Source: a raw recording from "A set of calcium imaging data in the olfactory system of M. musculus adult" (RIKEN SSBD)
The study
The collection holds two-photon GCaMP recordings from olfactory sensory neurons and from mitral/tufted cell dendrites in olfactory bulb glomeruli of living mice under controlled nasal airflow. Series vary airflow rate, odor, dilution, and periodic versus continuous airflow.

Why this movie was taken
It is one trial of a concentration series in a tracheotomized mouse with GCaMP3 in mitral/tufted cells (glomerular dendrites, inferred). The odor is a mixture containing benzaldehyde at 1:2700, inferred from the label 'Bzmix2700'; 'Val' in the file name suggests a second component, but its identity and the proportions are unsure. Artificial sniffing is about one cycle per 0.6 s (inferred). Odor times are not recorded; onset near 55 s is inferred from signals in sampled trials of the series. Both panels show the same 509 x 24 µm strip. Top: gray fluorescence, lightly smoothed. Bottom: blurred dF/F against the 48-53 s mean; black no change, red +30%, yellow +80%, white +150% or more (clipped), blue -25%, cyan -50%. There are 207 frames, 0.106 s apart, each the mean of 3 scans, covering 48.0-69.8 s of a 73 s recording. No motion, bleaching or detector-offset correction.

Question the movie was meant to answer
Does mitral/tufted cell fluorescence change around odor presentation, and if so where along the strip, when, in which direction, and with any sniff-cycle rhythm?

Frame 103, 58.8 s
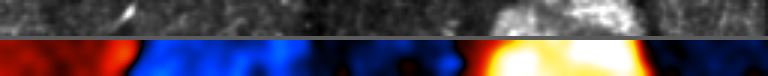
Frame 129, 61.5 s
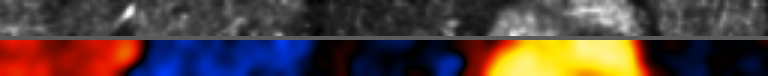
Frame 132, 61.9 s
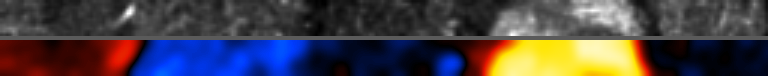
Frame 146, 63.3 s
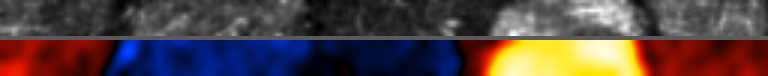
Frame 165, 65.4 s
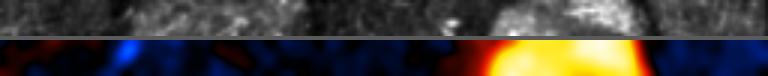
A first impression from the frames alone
Several distant structures change state within about 1 s near 62 s, in different directions. Seen: at 62.0-63.3 s the process collapses, the right-end tuft jumps up, the dense zone starts to recover, the local decrease at the punctum disappears, and the strong zone briefly rebounds from about +113% to +121%. The left-end tuft only weakens. Known: offset responses occur in bulb circuits. Inference: odor offset, a change in airflow or a switch in network inhibition could explain it. A brief rebound and slow fade of the strongest zone is not what simple removal of input predicts, unless odor lingers in the nose.

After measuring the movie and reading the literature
Bulb regions change when odor probably ends
In one recording from a mouse's olfactory bulb, about six seconds after an odor response began, two of seven measured regions changed abruptly (a fine process went dark and a quiet region brightened) while a strongly active region rebounded slightly and suppressed regions recovered slowly, most likely because the odor was ending, although its timing was not recorded.

What cannot be tested comes first. There is no valve log, no second trial and no axial stack, so the cause of the changes near 62 s is inferred. In the pixels, 2 of 7 measured regions change abruptly within one sniff of 62 s; the reader's picture of a whole strip changing state together is too strong.

The odor response starts at 56.0-56.3 s. Six seconds later the thin process loses its signal between about 61.8-62.2 and 62.9 s, ending at half its pre-odor brightness; its step is nearly five times any pre-odor step. The right-end region jumps at 61.9 s by twice its largest pre-odor step, in 3 of 3 sub-blocks, and relaxes by about 65 s. The strong zone makes no exceptional step, but its decline reverses: averaged over whole sniffs it rises from 0.997 to 1.095 dF/F before fading, in 3 of 3 sub-blocks.

The other regions are gradual. The punctum recovers over three seconds, the dense zone ramps from about 62.6-63.0 s, the left end continues an earlier decline, and the dim zone turns only at about 63.2 s. This two-sniff spread partly meets the reader's own refutation criterion.

Sniff rhythm gives mixed support. During odor it shrinks in 4 of 4 non-excited regions. At 62 s it returns promptly in 1 of 4, the right end; dense and punctum recover gradually and the dim zone falls further. The strong zone stays sniff-modulated at 65-69 s, so each sniff still drives it; lingering odor on a sensitive glomerulus is the simplest reading.

Could processing have produced this? Frames average three scans, are smoothed and lack motion correction. Averaging blurs timing by about 0.1 s and cannot create opposite steps. The process core saturates during odor, which understates its fall; dF/F clipping can only understate the strong-zone rebound. The 48-53 s baseline contains right-end drift but does not affect step size. In-plane motion is small. A brief texture change in the dense zone at 62.2 s leaves some room for axial motion, though dim and strong textures do not break.

Falling odor is the best explanation (about 0.7). Earlier weakening of left and strong at 60.9-61.3 s suggests a gradual fall. Release from inhibition is untested. OFF and inhibited responses side by side are known, as are mitral off-responses and slow offsets; only their coincidence in this strip is new. The source paper was not found.

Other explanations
(a) Motion, about 0.07. For: dense-zone texture similarity dips at 62.2 s, and axial motion cannot be measured in one plane. Against: at most about 0.15 px in plane; dim and strong textures show no break (0.976-0.977 and 0.995); all right-end pixels brighten. Local unmasking of different dendrites would also change dense texture.
(b) Airflow change alone, about 0.08. For: sniff amplitude and phase change by region (right-end phase 0.92 to 1.65 rad, dense 1.22 to -0.16, strong -0.39 to -0.14). My earlier statement that phase shifts little was wrong for the right-end. Against: the rhythm continues and right-end and dense return to near their pre-odor phase (1.96, -0.29), as odor removal predicts.
(c) Spontaneous network or brain-state switch, about 0.1. For: right-end drifts before odor, and regions co-fluctuate then (right-dim -0.51, strong-dim -0.55). Against: step size and timing.
(d) Unrelated regional drifts: about 0.15 for the gradual items; negligible for process and right-end step.
(e) Display or sniff-phase sampling: made the punctum change look sudden; does not make the strong rebound, which survives cycle averaging.

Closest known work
NEAREST: PMC3578271 (opened, passages): two-photon juxtaglomerular neurons with OFF and inhibited responses; varying odor duration proves OFF. Same: ON, OFF and inhibited structures side by side. Differs: interneurons, and it has the duration test missing here.
PMC4219419 (opened, passages): mitral cells occasionally show off-responses, almost 1000 tufted cell-odor pairs show none; mitral timing heterogeneous. Differs: somata.
PMC8059884 (opened, passages): glutamate and calcium on mitral/tufted dendrites; suppression, increases that return slowly after offset, sniff-coupled or tonic responses by glomerulus. Closest for the slow fade and rhythm differences.
PMC11908152 (opened, passages): excited and suppressed mitral/tufted glomeruli across concentrations; not about offset in the passages read.
PMC3610170 (opened, passages): sniff-locked mitral/tufted signals; apparent offset responses can come from sniff bursts.
PMC8127944 (opened, passages): plume tracking, onset and offset excluded.
PMC5719977 (opened): no match for offset terms.
Left as new: only the coincidence in one strip of a process switching off, a transient with prompt return of sniff rhythm, and a small rebound in a strong region.

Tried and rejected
First colour scale had residuals up to 48; replaced. Grid registration was biased to zero shift; replaced by parabolic correlation with injected shifts. Change-point fits used a 0.613 s period, the measured one is 0.597-0.605 s; rechecked at 0.599 s. Broad-window fits (60-66 s) locked onto other features in strong, dense and process. A two-cycle step statistic did not separate strong, dense, left or dim from steps elsewhere, and barely separated right-end (0.069 against 0.066 after 64 s, where its transient ends). My earlier 'threefold' loss of right-end rhythm used the whole baseline, which was drifting down; against 53-55.4 s it is about 2.2-fold. A neighbourhood-wide return of rhythm at 62 s was rejected (1 of 4). Whole-field brightness artefact excluded by opposite signs.

